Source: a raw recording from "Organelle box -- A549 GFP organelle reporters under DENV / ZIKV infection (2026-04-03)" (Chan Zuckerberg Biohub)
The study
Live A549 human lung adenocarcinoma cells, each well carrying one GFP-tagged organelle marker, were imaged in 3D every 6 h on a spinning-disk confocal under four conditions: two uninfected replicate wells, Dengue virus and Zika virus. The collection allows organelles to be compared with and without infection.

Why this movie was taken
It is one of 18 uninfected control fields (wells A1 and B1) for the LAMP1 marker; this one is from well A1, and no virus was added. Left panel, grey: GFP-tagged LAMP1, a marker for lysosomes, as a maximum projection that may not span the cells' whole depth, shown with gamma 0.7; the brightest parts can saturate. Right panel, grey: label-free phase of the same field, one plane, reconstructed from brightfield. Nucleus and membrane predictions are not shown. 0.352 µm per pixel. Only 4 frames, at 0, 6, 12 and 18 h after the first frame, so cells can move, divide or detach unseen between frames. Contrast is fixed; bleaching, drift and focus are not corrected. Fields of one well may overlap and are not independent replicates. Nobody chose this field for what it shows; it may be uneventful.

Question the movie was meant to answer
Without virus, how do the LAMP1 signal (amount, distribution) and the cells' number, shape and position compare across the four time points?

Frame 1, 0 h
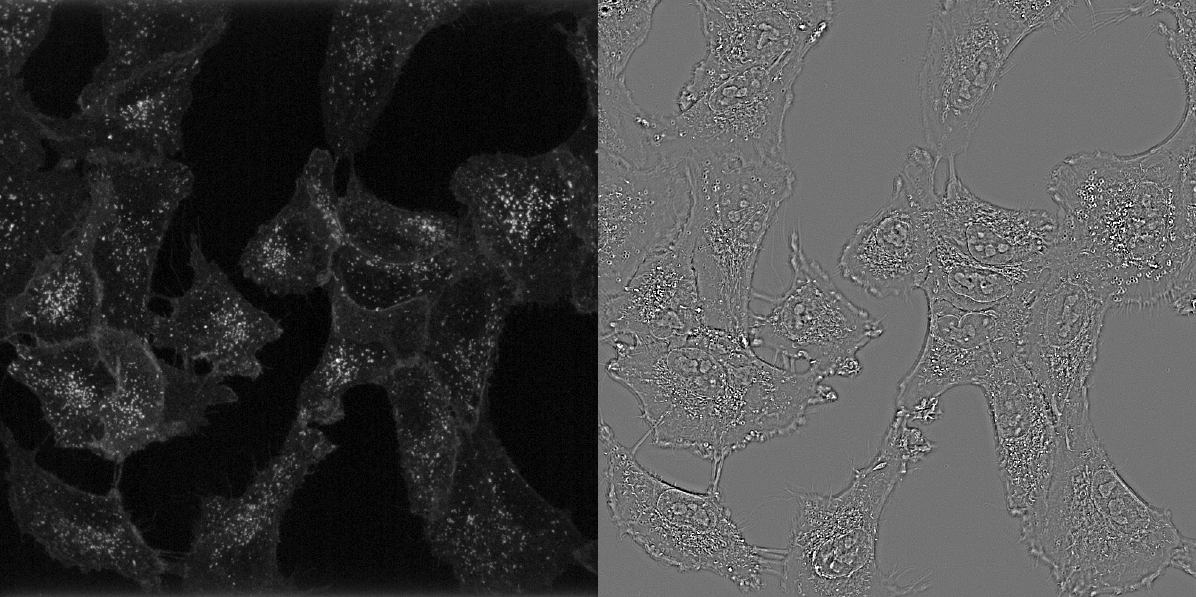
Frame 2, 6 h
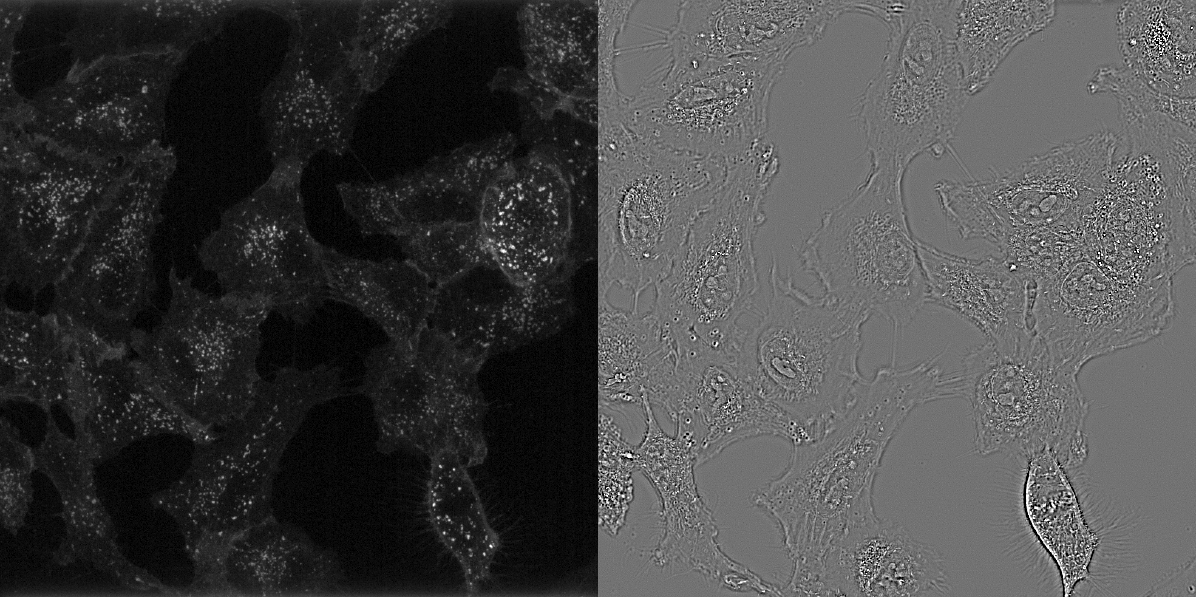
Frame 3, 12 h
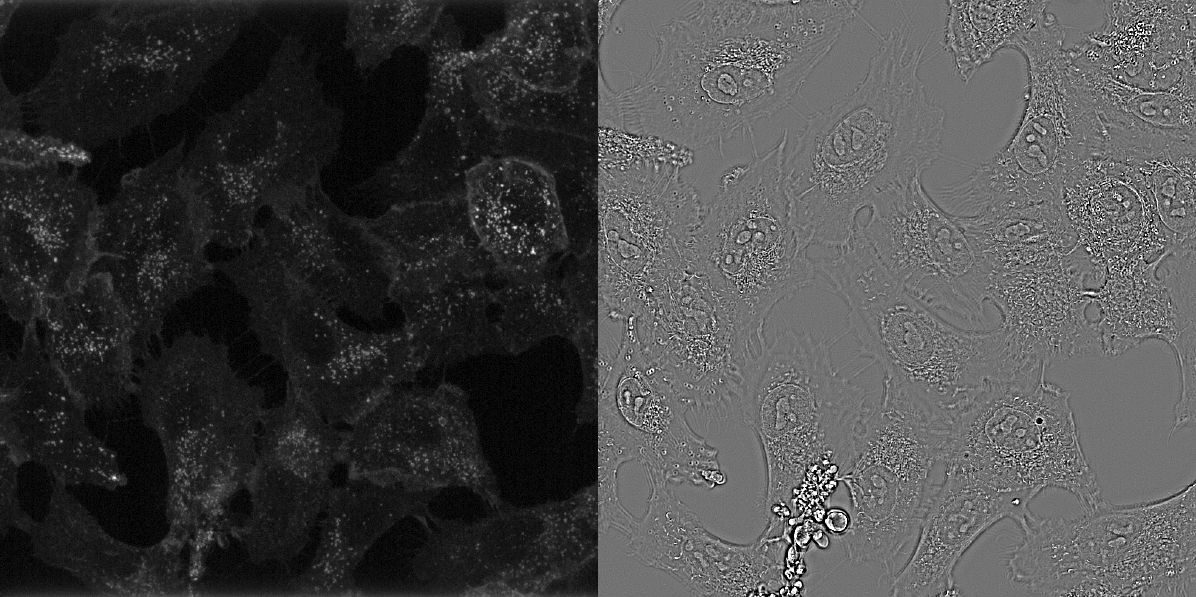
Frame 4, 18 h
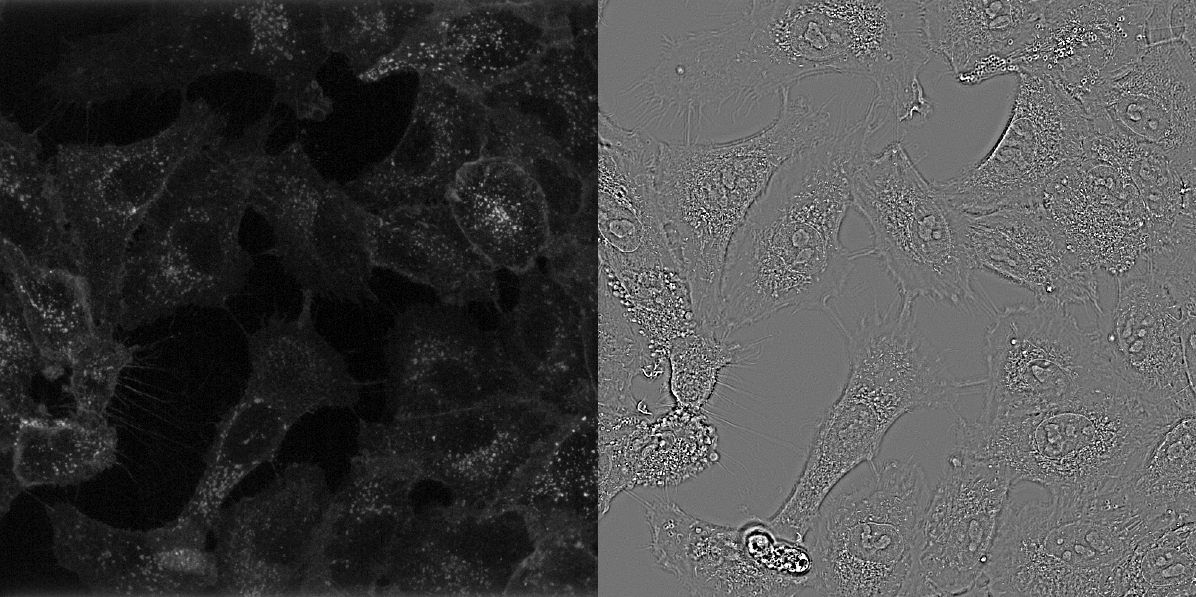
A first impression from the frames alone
One uninfected cell appears to disperse and then regroup its lysosomes over 18 h. Seen: at 0 h a broad central cloud of LAMP1 puncta; at 6 h large, bright puncta lie in a ring around a nearly empty middle inside a bright outline; at 12 h they are partly back around a distinct nucleus; at 18 h they form a tight, finer cluster. The notes give mean distances from the cluster centre of about 8, 11, 10 and 6 µm. Known: kinesin and dynein can move lysosomes out and in, with nutrient and growth signals shifting the balance. Inference: a cell-autonomous, reversible excursion, since neighbours do not do it together. Rounding and respreading, or projection of a cell that thickened, could give the same ring. Identity across 6 h gaps is probable only. If real, it is large enough to be mistaken for a viral effect.

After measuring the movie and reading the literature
Lysosomes spread evenly, then gather again
In one uninfected cell, the brightest lysosomes were clustered at the start, spread evenly through a smaller-looking cell at 6 hours and were partly clustered again by 18 hours, but there is no sign that they moved out to the cell's edge, and changes in cell shape explain part of it.

Three tests this claim needs could not be run: the z-stack, close-interval tracking, and a centrosome or microtubule marker. One that could be run came out partly against my first reading, as set out below.

In one cell of one uninfected field, the brightest LAMP1 puncta do lose and partly regain their clustering. The 20 brightest lie on average 7.4, 12.3, 9.7 and 7.4 µm from their centroid at 0, 6, 12 and 18 h. Compared with points scattered evenly inside the same outline, the top 40 are clustered at 0, 12 and 18 h but not at 6 h. The change fades as dimmer puncta are added: for the top 60, 6 and 18 h can hardly be told apart. The reader's 6 µm ending depends on a cut-off that 13 puncta pass, in a field whose puncta are dimming.

The ring is weaker than it looks. Only the 20 brightest hint at avoiding the nucleus at 6 h; the top 40 and 60 fit an even spread. Nor is there export to the cell edge: 0 of 40 bright puncta lie more than 10 µm from the nucleus at 6 h, against 15% at 0 and 18 h. That test is blunt, because just 2% of the shrunken outline lies so far out. Scored relative to the cell edge, puncta do move outward and partly back, which favours the reader.

Geometry accounts for part of this. The drawn outline drops 40% by 6 h, and the shift from a one-sided to a central to a one-sided cloud matches what even filling would give as the nucleus changes place. It does not account for the return of clustering from 6 to 18 h at constant outline. I infer an ordinary loosening and re-forming of a near-nuclear cloud. Cause, motors, cell-autonomy and thickening are untested; identity from 0 to 6 h is only probable.

Projection could produce part of the pattern: stacked layers merge, the stack may be cut short, nuclei come from one phase plane, and outlines are by hand. Six-hour sampling hides what happened between.

Of 70 other cell-time points, 38 are at least 11.5 µm spread, so the 6 h state is ordinary; the tight 0 h state is the rarer one. None of five other movies showed a clear disperse-and-regroup sequence, though two held bright cells that changed arrangement.

No paper accompanies the record. The closest opened paper describes a perinuclear cloud of shifting distribution, and includes A549. What remains is one unperturbed example, and a caution: report cell area and nuclear position with any lysosome-spread score.

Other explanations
1. Directed outward transport and return, about 15%. For: loss and return of clustering, edge-relative measures, radius/cell size 0.36, 0.65, 0.55, 0.50. Against: 0 of 40 bright puncta beyond 10 µm of the nucleus at 6 h, weakened because only 2% of the footprint was that far out. Motors untested.
2. Different or overlapping cells in some frames, about 12%. For: outline and shape change from 0 to 6 h; the 0 h right border overlaps a neighbour and some 6 h granules lie outside my outline; summed projected signal falls 31% from 0 to 18 h while the rest of the field does not fall. Against: position held; coarse granules at 0 and 6 h; the same bright oval outline at 6, 12, 18 h.
3. Threshold, dimming or small-sample effect for the whole pattern, about 5%. It exaggerates the 18 h tightness and the pattern fades when more puncta are used; 0 versus 6 h survives equal-number sampling at top 20 and top 40.
4. Cell-cycle event in a gap, about 3%. A nucleus outline is visible at all four times and no daughter pair was seen, but 6 h gaps could hide one.

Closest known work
Nearest: PMC8938454 (opened, passages). Says lysosomes lie mainly in a perinuclear cloud, that distribution is not static, and that RUFY3 loss moves them outward in several lines, A549 included. Same: cell line and the cloud. Differs: perturbed cells; no unperturbed single cell followed in the passages read.
PMC12849086 (opened, passages): counts lysosome area beyond 10 µm from the nucleus; starvation moves lysosomes inward. Same: measure, adapted here to puncta. Differs: U2OS/HEK293A, starvation, population means.
PMC8414588 (opened, passages): review; lysosomes disperse in mitotic rounding and recluster in telophase. Same: disperse-recluster order. Differs: mitosis.
Not opened, openings only: PMC8834581, PMC9452499, PMC10942803.
Left as new: only a single unperturbed example at 6 h spacing.

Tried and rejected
- My earlier claims withdrawn after a check: that the 6 h ring is clearly the nucleus (only the brightest 20 hint at it); that lysosomes are shown to be closer to the nucleus (ranges overlap and little space was farther out); that summed LAMP1 supports a taller cell; that the cloud's polarity itself changed (uniform filling predicts the offsets).
- Fixed-threshold radii: confounded by field-wide dimming; replaced by equal-number puncta.
- Comparison: 70 cell-time points, not 70 cells, from this field (4 times) and two B1 fields (2 times each). 11 of 70 (16%) had puncta polarity at or below 0.25; the target was 0.67, 0.27, 0.47, 0.66 (others' median 0.45, 90th percentile 0.62). 38 of 70 (54%) had mean radius at or above 11.5 µm, so the target's 6 h spread (11.1 by this method) is ordinary and its 0 h tightness (8.2) is the unusual state. By this method the 18 h radius is 9.3. Rough hand-marked nuclei, no outlines; not tracked.
- Bright cells elsewhere: central density in DENV_7 0.74, 1.84, 1.89 (0-12 h; 18 h not matched); B1 0.30, 1.95, 1.08, 0.58, which does not show a lasting regrouping. Other nuclei lie in the B1 circle; identity by eye.
- Neighbour-by-neighbour tracking and full 3D: not done/not possible. So 'neighbours do not do it together' is untested.

